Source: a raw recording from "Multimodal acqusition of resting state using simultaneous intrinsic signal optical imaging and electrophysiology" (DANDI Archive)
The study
Sensorimotor cortex of two anesthetized squirrel monkeys was recorded at rest over 35 sessions, with intrinsic signal optical imaging and a 32-channel linear electrode array at the same time, so that spontaneous blood-related fluctuations can be compared with local neural activity.

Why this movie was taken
It is one session of that collection, not chosen for its content. Monkey CS, adult male, 15 years; recording site motor/premotor; no stimulus. No dye: 630 nm reflectance, which varies mainly with blood oxygenation and volume; single cells are not resolved. Left: still reference image of surface vessels, contrast-stretched, the same in every frame. Right: reflectance change (dR/R); mid-gray is none, darker usually more deoxygenated hemoglobin, brighter less; fixed contrast -0.057% to +0.057%. Harsh black-and-white speckle is likely glare, electrode or noise. The clip is 160 frames, 0 to 159 s, from raw frames 872-1191 of 1810 (2 per second), averaged in pairs, smoothed by 0.7 px. The data were already processed by the authors, apparently filtered to slow fluctuations; no motion correction was added. Scale not recorded; the view may be rotated or mirrored. The electrical recording is not shown.

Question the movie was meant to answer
How, if at all, does the reflectance of the cortical surface vary over time and space at rest?

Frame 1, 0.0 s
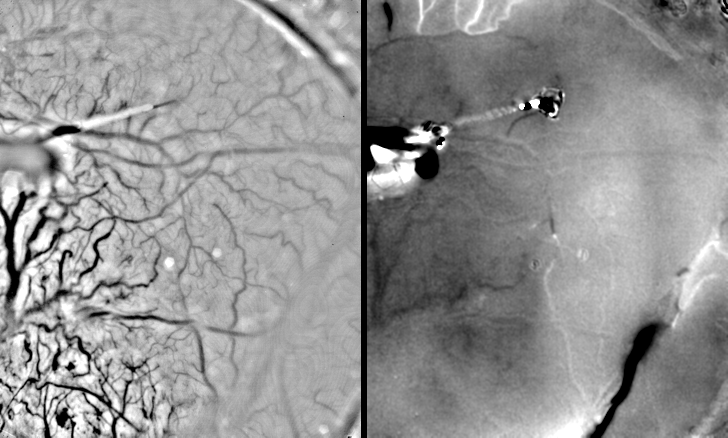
The motor and premotor cortex is a sheet of neurons and glia fed by surface arteries that send branches down into the tissue, and drained by veins that return to the surface. Neurons consume oxygen continuously. Arterioles normally dilate when local activity rises, and the extra flow usually outstrips consumption, washing deoxyhemoglobin out of capillaries and veins. At 630 nm deoxyhemoglobin absorbs far more than oxyhemoglobin, so reflectance follows this balance, with blood volume contributing. With no stimulus, the recording asks whether blood content drifts on its own and whether it does so by cortical territory or along vessels. In other work, such slow fluctuations partly track neural activity, but vasomotion and systemic changes in blood pressure or breathing also contribute.

Here the cortex is already uneven. Tissue around and below the electrode shaft is darker, suggesting relatively more deoxyhemoglobin or blood, while a broad territory beyond the tip is brighter, suggesting less. The gradient crosses many small vessels, so it probably includes capillary-bed blood. Several vessels stand apart from their surroundings: a thin branch is bright and another is dark. A large band at the margin, called the marginal vessel here, is strongly dark, but the reference image shows only a blurred, weakly absorbing band there, so it may be a fold or tissue edge, and slight movement could produce its contrast. One frame cannot show whether these differences are rising or fading.

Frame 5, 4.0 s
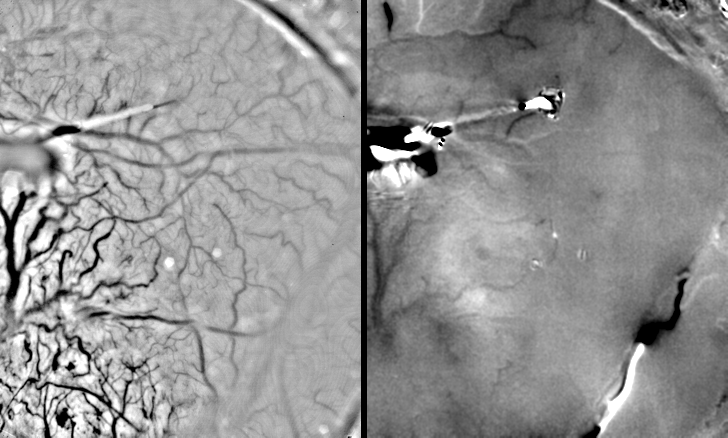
The cortical territories are exchanging states rather than drifting together. Tissue below the electrode shaft steadily loses absorbing blood or deoxyhemoglobin, going from dark to bright within 4 s, while the territory beyond the tip loses its brightness and returns close to baseline. The brightening begins in a small patch and then forms an uneven ring around a darker center, while a patch farther from the shaft stays dark. The whole-field average hardly moves in this recording, about 0.001% against 0.014% at a typical point, so swings shared by all of the cortex, such as those from blood pressure, seem to have been removed in processing. That isolates local differences, but removing a shared signal also pushes some regions toward opposite signs (PMC5489207). Local inflow probably now exceeds oxygen use here relative to the rest of the field, through spontaneous activity or vasomotion; the movie alone cannot separate these.

Vessels follow their own course. A winding branch stays dark as its surrounding tissue brightens, either a vein still carrying deoxygenated blood or an arteriole holding more blood. The thin bright branch fades into the background. The large marginal vessel reverses by segment: one stretch turns from dark to bright while the adjoining one darkens, perhaps from changing caliber or blood content, though slight movement could contribute.

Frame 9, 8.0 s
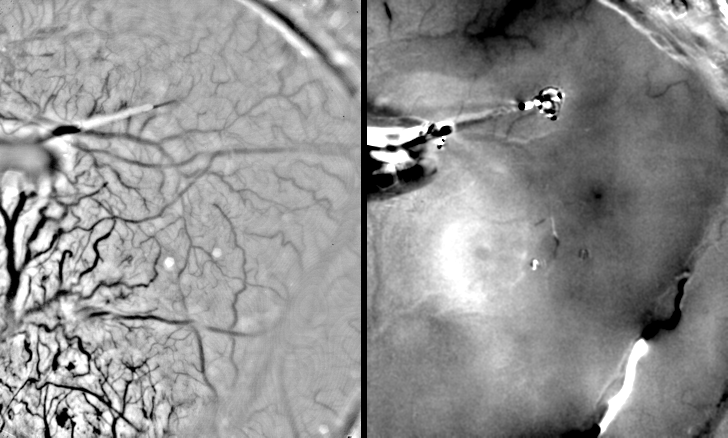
The cortical exchange continues past baseline: tissue below the shaft keeps losing deoxyhemoglobin or blood, while the territory beyond the tip gains it. The brightening builds steadily over 4 s, strongest in a crescent on one side of the fixed dark center. The patch farther out that had stayed dark now fades toward neutral, so the low-absorption state is spreading or arriving there late. The crescent's smooth, nearly circular edge ignores the vessels, so a surface optical effect may add to it.

The winding branch loses its dark contrast, and part of its lower arc turns slightly bright. A draining vein receiving better-oxygenated blood after its tissue could do this, though a narrowing arteriole could too.

Beyond the tip, a small focus darkens from about 5 s within the broader dimming, possibly around a penetrating vessel. Across the shaft, a branching vessel and its surrounding tissue darken strongly from 5 to 8 s, suggesting local blood pooling or falling oxygenation. Opposite changes in neighboring territories fit regional vascular control, neural or vasomotor, though with the shared part of the signal apparently removed, territories that merely changed by different amounts would also look opposed.

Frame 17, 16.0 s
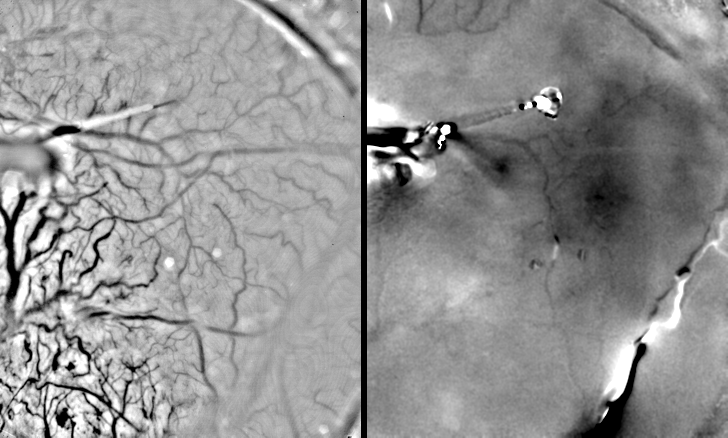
The bright state below the shaft is ending: absorbing blood or deoxyhemoglobin returns, and the crescent fades between 9 and 16 s to near baseline. The whole swing took about 15 s, a pace that fits slow vasomotion or a spontaneous neurovascular response. The winding branch stays bright from 9 to 13 s while its tissue is already dimming, then fades. That lag favors a vein carrying away better-oxygenated blood over a narrowing arteriole.

Beyond the tip, the small focus widens into a broad dark patch by 11 to 13 s, then softens slightly. From about 12 s a long vessel beside it darkens, probably draining less-oxygenated blood, though dilation is possible. Across the shaft, tissue recovers toward baseline, leaving only its vessels faintly dark.

A second focus darkens near the shaft from 13 s, but its straight streak to the electrode suggests a shadow. Along the marginal vessel, bright and dark strips now lie side by side, making movement likelier than caliber change.

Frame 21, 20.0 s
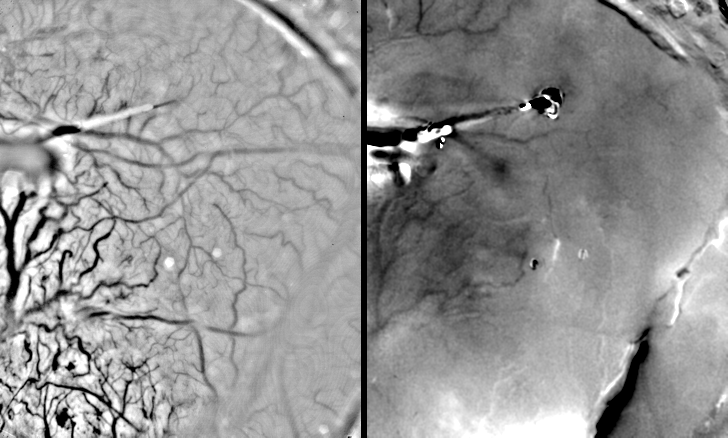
The cortical exchange reverses again. Tissue below the shaft passes baseline and gains absorbing blood or deoxyhemoglobin, darkening steadily from about 17 s. Beyond the tip, the dark patch dissolves by 20 s as its blood content or oxygenation recovers. The first territory has thus gone dark, bright and dark in about 20 s. That pace lies within known vasomotor bands (0.04 to 0.2 Hz for the muscle-driven one, PMC11068774), but the signal holds almost nothing outside about 0.01 to 0.08 Hz, so the filter allows only slow swings and would hide faster vasomotion; the pace cannot identify the cause.

Below the shaft, the vessel tree darkens with its tissue. The winding branch's lower arc is faintly dark by 17 s and distinct at 18 s, while nearby tissue is still near baseline. This early change weakens my earlier vein reading: arteriolar dilation adding blood is also plausible. The long vessel beyond the tip fades with its tissue, but another branch running from the shaft darkens.

Across the shaft, tissue and vessels darken again. The distal margin brightens strongly from 18 s, but with concurrent reversals in electrode glare, slight motion may contribute.

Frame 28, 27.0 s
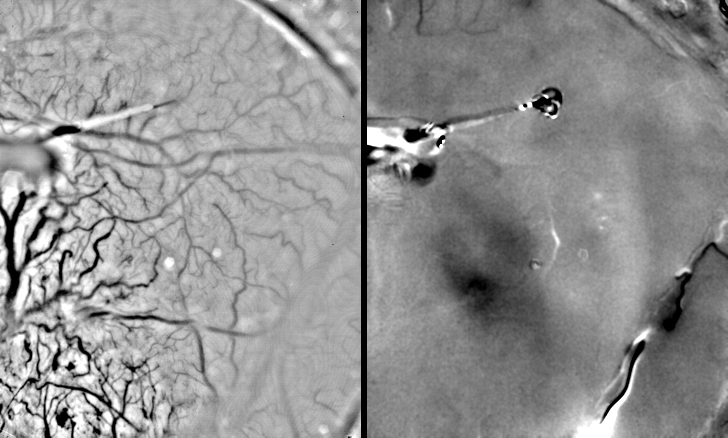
The large swing is subsiding, and absorbing blood or deoxyhemoglobin becomes confined to one small territory. Below the shaft, the broad darkening contracts to a compact patch by 24 s, then settles mainly into a focus on its lower side by 27 s, while the surrounding cortex returns to baseline. Local consumption may still outrun supply there, or local blood volume may remain raised.

The vessel tree clears before this tissue: the winding branch's dark arc is lost by 24 s. Having also darkened early, it now fits an arteriole that dilated and recovered ahead of its capillary bed better than a vein draining it. The thin branch farther out does the opposite, brightening along more of its length from 24 s, perhaps by narrowing or carrying better-oxygenated blood.

Across the shaft, tissue recovers mostly after 25 s, later than the vessel tree below. The distal brightening recedes. The marginal vessel reverses contrast again in paired strips, still favoring movement, and the smooth-edged bright band nearby ignores vessels, so it may be optical.

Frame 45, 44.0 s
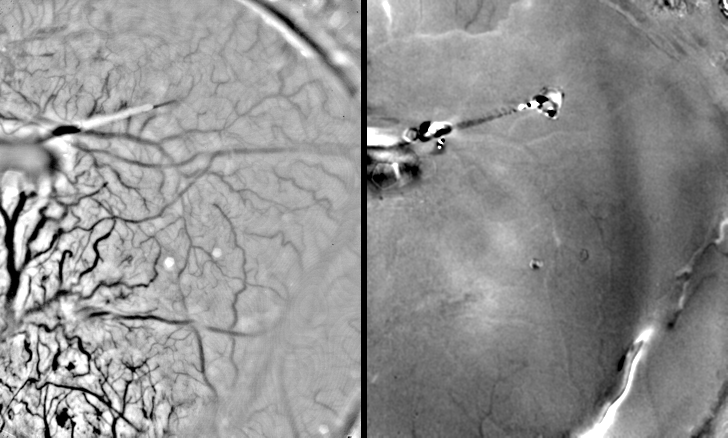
The small territory below the shaft was not settling, as I suggested. It gains absorbing blood or deoxyhemoglobin again, its darkest area spreading nearly fivefold from 27 s to a peak near 36 s, then clearing within about 5 s and turning bright by 44 s. Slow build-up and quick recovery suggest that fresh inflow finally washed it out, although slow-band filtering can itself add a bright lobe after a long dark phase. Tissue beyond the tip again does the opposite, brightening to 36 s and fading by 41 s, but the long dark phase makes a regular rhythm less likely.

As the focus dissolves, the winding branch stays dark at 41 s and leaves a trace at 44 s, which revives the vein reading over the arteriole.

The thin branch divides into a bright upper and a dark lower stretch at 30 to 33 s, then its lower stretch brightens by 38 s, perhaps from segmental tone or a passing change in oxygenation. Across the shaft, the marginal vessels turn bright branch by branch from 35 to 38 s, the first of them one to two seconds before the tissue between them, which peaks at about 41 s; this is consistent with vessel-led change. Fine relief over many vessels near 36 s suggests that slight movement contributes.

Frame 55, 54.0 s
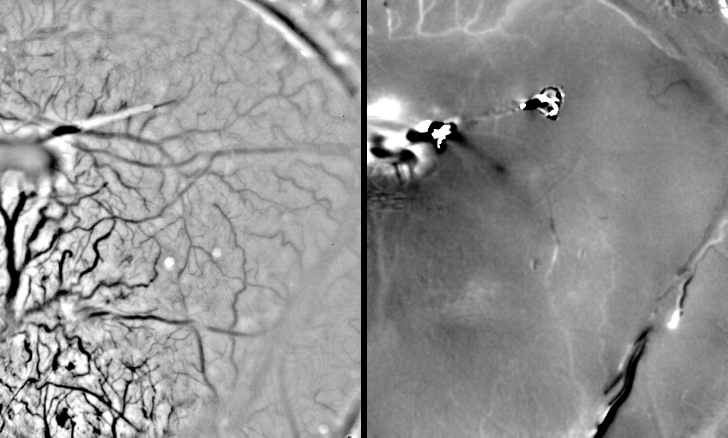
Fresh, better-oxygenated blood washes through the territory below the shaft and into its drainage. Tissue brightens from 44 to about 49 s, then fades quickly and is slightly dark near the shaft by 54 s. The winding branch and its neighbours, faint at 46 s, stand out at 49 s, converging on one trunk. They remain distinct at 51 to 52 s as tissue dims, and the trunk is the last trace at 54 s. This tissue-to-trunk order, in vessels strongly absorbing in the reference image, now favors veins carrying oxygenated blood away; the arteriole reading of the winding branch looks wrong.

The territory beyond the tip again does the opposite, dark to about 49 s and brighter by 54 s. Across the shaft, marginal vessels swing from dark at 46 to 49 s to a bright branching tree, probably losing deoxyhemoglobin or volume.

The thin branch swaps its bright upper and dark lower stretches, which could be local tone or slight movement. The straight dark streak returns with changing electrode glare, supporting a shadow, and the marginal vessel's paired strips still suggest movement.

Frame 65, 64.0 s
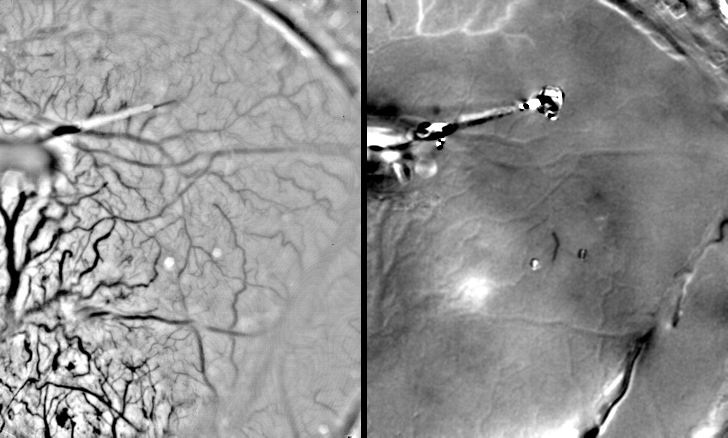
Tissue below the shaft gains absorbing blood or deoxyhemoglobin and then loses it. It darkens most near the electrode base by 56 to 57 s, still dark at 59 s, while cortex farther from the shaft and its fine vessels brighten. By 61 s the pattern is turning over: the first territory brightens and the farther cortex fades, with a small focus beyond it dark by 64 s.

The washout is not uniform. A compact patch, faintly bright and ring-like at 56 to 57 s, becomes the brightest tissue by 61 s and stays so. It sits at the very site of the dark focus of 27 to 40 s, so the same small unit can swing either way. It brightens before most of its surroundings, so inflow probably rises first in this local supply unit, although neural activity cannot be confirmed.

The thin branch loses its bright lower stretch by about 61 s and is dark along it by 64 s, possibly through changing oxygenation or tone. The marginal vessels across the shaft stay bright, outlasting this swing. Paired relief along many vessels from 61 s suggests slight movement, so these contrasts cannot establish drainage order here.

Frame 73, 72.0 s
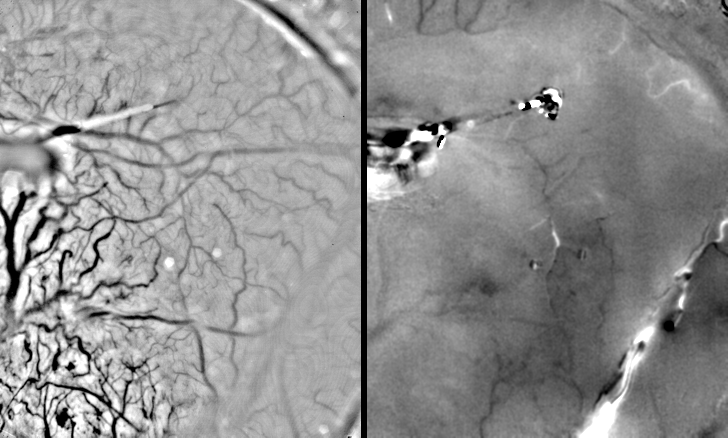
The compact supply patch below the shaft loses its oxygenated surplus: it fades quickly from 65 to 68 s, and a dark focus appears at its edge by 69 s and replaces it by 71 s. The focus sits where a faintly darkened branch leads away, so deoxygenated blood is probably collecting in a small vein, though dilation there could also absorb more light.

Cortex farther from the shaft darkens broadly to about 69 s, then partly recovers. What remains is a strip flanked by fine dark vessels, suggesting blood content differs by small vascular territory. Another fine vessel tree darkens farther down from 67 s.

The thin branch turns bright in its upper stretch by 68 s and in its formerly dark lower stretch by 71 s, while vessels continuous with it stay dark; local narrowing is plausible. Across the shaft, the marginal vessels and nearby tissue brighten to 68 s, then the vessels flip dark by 72 s. Electrode glare changes simultaneously, so movement may sharpen these flips, although the paired relief has largely faded.

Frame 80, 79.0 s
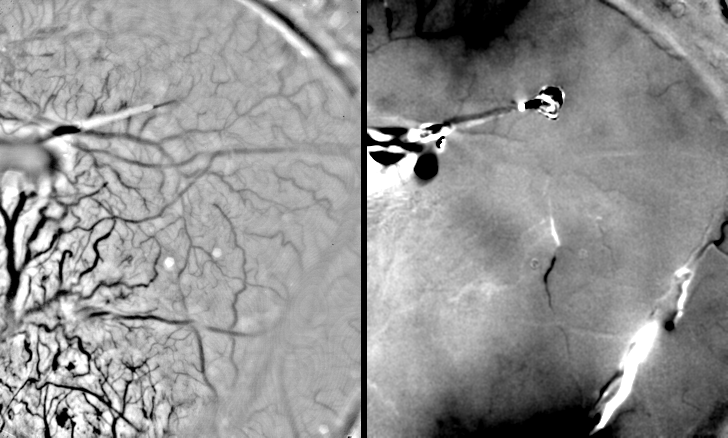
Blood is redistributing between the center and opposite margins of the cortex. Tissue below the shaft loses absorbing blood or deoxyhemoglobin: its dark focus dissolves by 74 s and a broad area brightens by 76 s, but a neighboring patch nearer the shaft darkens. The brief life of that focus suggests a passing local shortfall. A branch that absorbs strongly in the reference image brightens with the tissue at 76 to 78 s, as expected of a vein receiving better-oxygenated blood.

Across the shaft, vessels already dark at 72 s are followed by spreading tissue darkening from 74 s, so the vascular change again leads. The far margin below darkens too. Reduced inflow or local pooling could explain both, but a smooth black disc and shifting glare at the electrode make some optical contribution possible.

The thin branch keeps its upper stretch bright while its lower one turns sharply dark by 76 s. This repeats the 30 to 33 s pattern. Each stretch changes evenly across its width, without the paired light and dark edges that movement makes, which favors segmental tone or local oxygenation.

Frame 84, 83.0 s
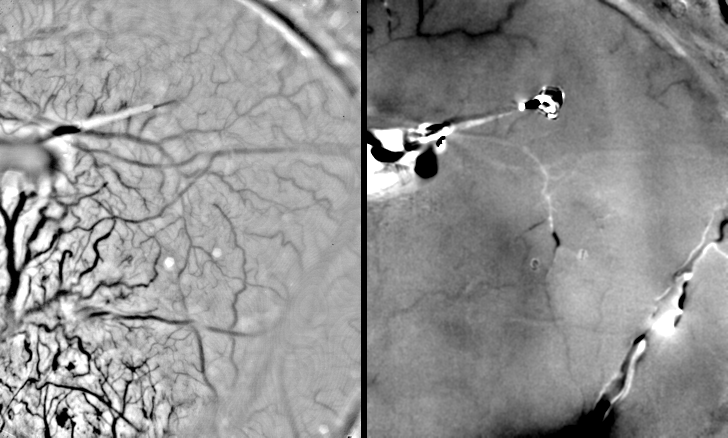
The exchange between center and margins is unwinding. Tissue below the shaft loses its oxygenated surplus, dimming broadly from 80 s to slightly below baseline by 83 s, while both dark margins recover. Across the shaft, tissue clears mostly after 81 s but a branching vessel stays sharply dark, as expected of a vein still draining deoxygenated blood; its early darkening therefore did not prove that vessels drive the tissue. Below the shaft, a branch that was bright in part at 79 s keeps a trace of brightness as tissue dims, then darkens along its length by 83 s, again like a vein following its capillary bed.

The thin branch changes along its length. Brightness extends toward the shaft and into fine side branches, while the dark stretch fades below and moves up to the bend by 83 s. My fixed segmental tone now looks too simple: a dilation or an oxygenation boundary travelling toward the shaft is plausible, and the even change across the vessel's width makes movement an unlikely cause. The marginal vessel breaks back into paired strips, still suggesting motion.

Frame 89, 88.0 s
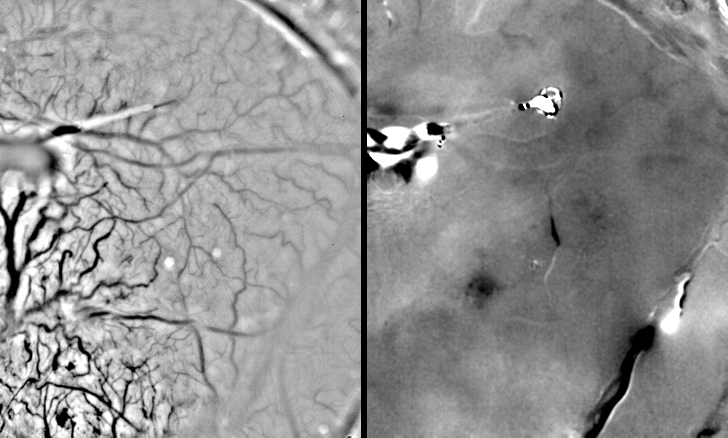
Absorbing blood or deoxyhemoglobin is being concentrated into a small unit below the shaft while its wider territory is relieved. A focus emerges at 84 to 85 s and darkens steadily to 88 s, as the surrounding dimness breaks up and tissue nearer the shaft brightens. Fine dark processes radiate from it, suggesting a penetrating vessel and its capillary bed. The dark branch leading from it toward the thin branch fades as the focus deepens, so simple drainage does not fit; local dilation, or oxygen use exceeding supply, is plausible. A weaker focus beyond the thin branch peaks around 86 to 87 s, then softens as cortex beyond the tip dims.

The thin branch reverses again: its upper brightness fades, darkness extends from the bend toward the shaft, and brightness extends below. This progression favors travelling tone or oxygenation. Across the shaft, tissue brightens and part of the dark vessel turns bright by 85 to 86 s. The marginal vessel darkens strongly as electrode glare flips, so motion may contribute.

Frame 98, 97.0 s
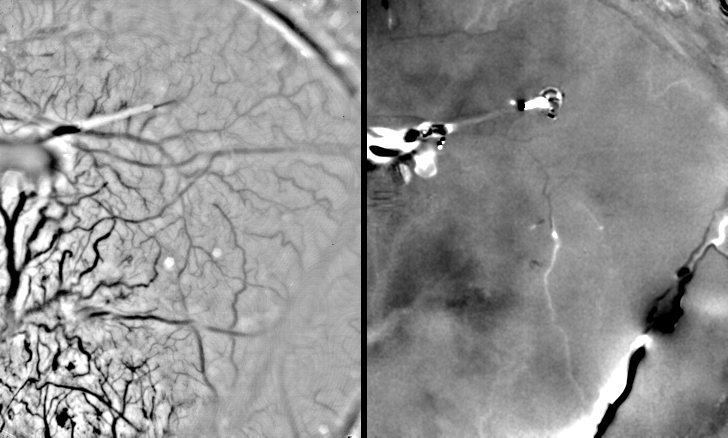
The small unit below the shaft gives up its concentration of absorbing blood or deoxyhemoglobin, but its territory does not stay relieved. The focus softens slowly from 90 to 94 s, while the bright tissue nearer the shaft persists to 92 s, turns neutral by 94 s and is broadly dark by 96 to 97 s. The focus is absorbed into this darkening, so the local shortfall, or rise in blood volume, gives way to a regional one. Fine branches on its margin stay faintly bright as the tissue darkens, as expected of veins still carrying earlier, better-oxygenated blood.

The thin branch's dark stretch retreats toward the shaft as brightness advances behind it: the stretch below the bend is already bright, the bend itself turns bright by 93 to 94 s, and the stretch on the shaft side loses its darkness only by about 96 s. Brightness meanwhile strengthens down to the distal margin, and a neighboring branch also brightens. A narrowing or a better-oxygenated boundary moving toward the shaft could explain this; the even change across the vessel makes movement unlikely.

Across the shaft, tissue darkens mainly after 94 s, alongside the territory below, so these regions now move together. The marginal vessel's rapid segmental flips and smooth halo still suggest movement.

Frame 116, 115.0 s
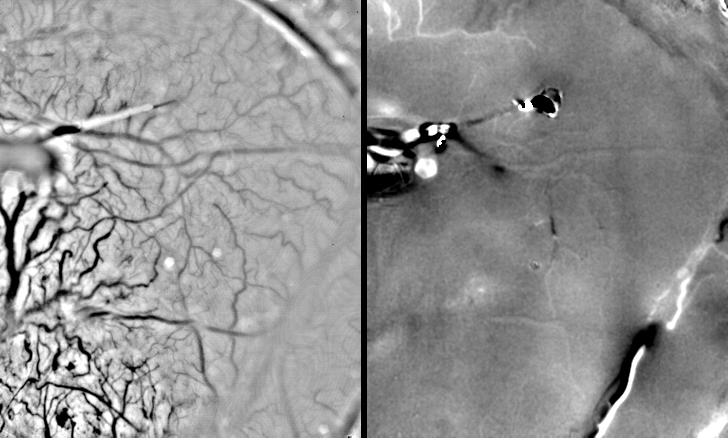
Absorbing blood or deoxyhemoglobin contracts back from the wider territory below the shaft into a compact focus, which is then washed out. The broad darkening narrows after 100 s, deepens to 106 to 109 s, breaks up by 112 s, and leaves a bright patch at the same spot by 115 s. This slow build-up and quick overshoot repeats the 36 to 44 s sequence. It fits delayed local inflow that exceeds oxygen use, although the slow-band filter could exaggerate the overshoot. The regional shortfall I described at 97 s was therefore only a stage around this unit.

Across the shaft, marginal vessels and tissue brighten from 103 s and peak near 106 to 109 s. The vessel tree stays bright at 115 s as tissue returns to baseline, as veins still carrying better-oxygenated blood would.

The thin branch's brightness retreats toward the shaft by 103 s, while its bend turns dark and stays so until 115 s; from about 106 s the darkness spreads from the bend toward the shaft. This repeats the direction of travel seen at 83 to 92 s. Two small glare spots and a transverse vessel gain paired relief, so the field does shift slightly, but the branch itself darkens evenly across its width. The smooth bright band beyond the branch ignores vessels and may be optical.

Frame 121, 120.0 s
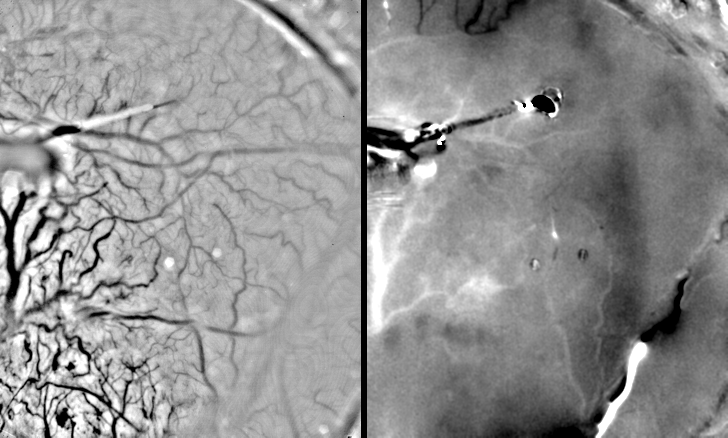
The washed-out unit below the shaft is now sending its oxygenated surplus into a large surface vein. The patch is already bright at 115 s and grows stronger and wider to 118 s. The branch leaving it emerges at 117 to 118 s, and the trunk it joins goes from faint at 116 to 117 s to the brightest vessel here by 119 to 120 s. The trunk absorbs strongly in the reference image and collects other brightening branches, so falling deoxyhemoglobin in pooled venous blood explains this well; reduced volume could add to it.

The surplus stays local. Tissue just across the branch darkens into a row of small foci, and the far margin darkens from 118 s, suggesting separately supplied territories. Beyond the tip, a broad band darkens, though its straight edge could be partly optical.

Across the shaft, some marginal vessels turn dark from 116 to 117 s, about two seconds before the tissue between them dims below baseline and a dark halo gathers around them. Vessels have led tissue here before, at 35 and 72 s, which fits vessels dilating or carrying less-oxygenated blood first. The thin branch's bend flips bright, then brightness extends toward the shaft, as in its earlier travelling changes.

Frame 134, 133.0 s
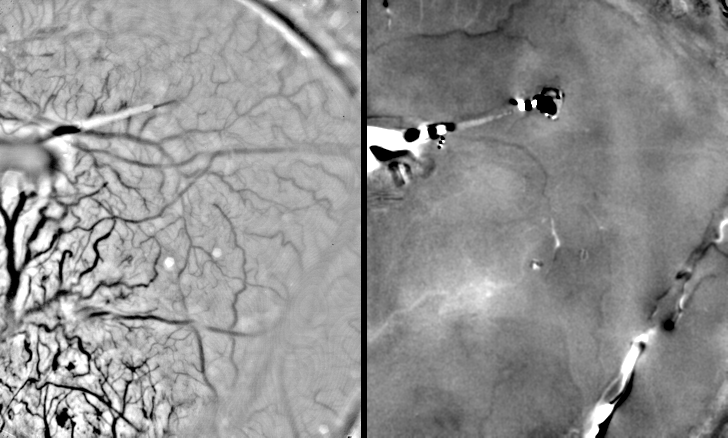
The cortex splits into a well-oxygenated territory below the shaft and a deoxygenated or blood-rich one beyond the thin branch, then evens out. Tissue below the shaft brightens broadly from 124 to 129 s as the neighbor darkens along a sharp border, and both approach baseline by 133 s. Only the washed-out unit and its branch stay clearly bright.

The trunk dims by 124 s and is nearly lost by 126 s, while this tissue is still brightening. So it was not simply carrying that unit's surplus, as I suggested; mixing with other venous blood or a change in its volume is likelier.

Beyond the thin branch, a winding vessel stays bright in already dark tissue until 124 s, turns dark by 126 to 129 s, then fades with it, resembling a vein following its capillary bed. The thin branch darkens from the shaft to its still-bright bend by 129 s, perhaps through local tone, though movement could contribute. The straight-edged band reverses faintly, keeping an optical contribution possible.

Across the shaft, the marginal vessels clear, but by 133 s a long vessel and nearby tissue darken.

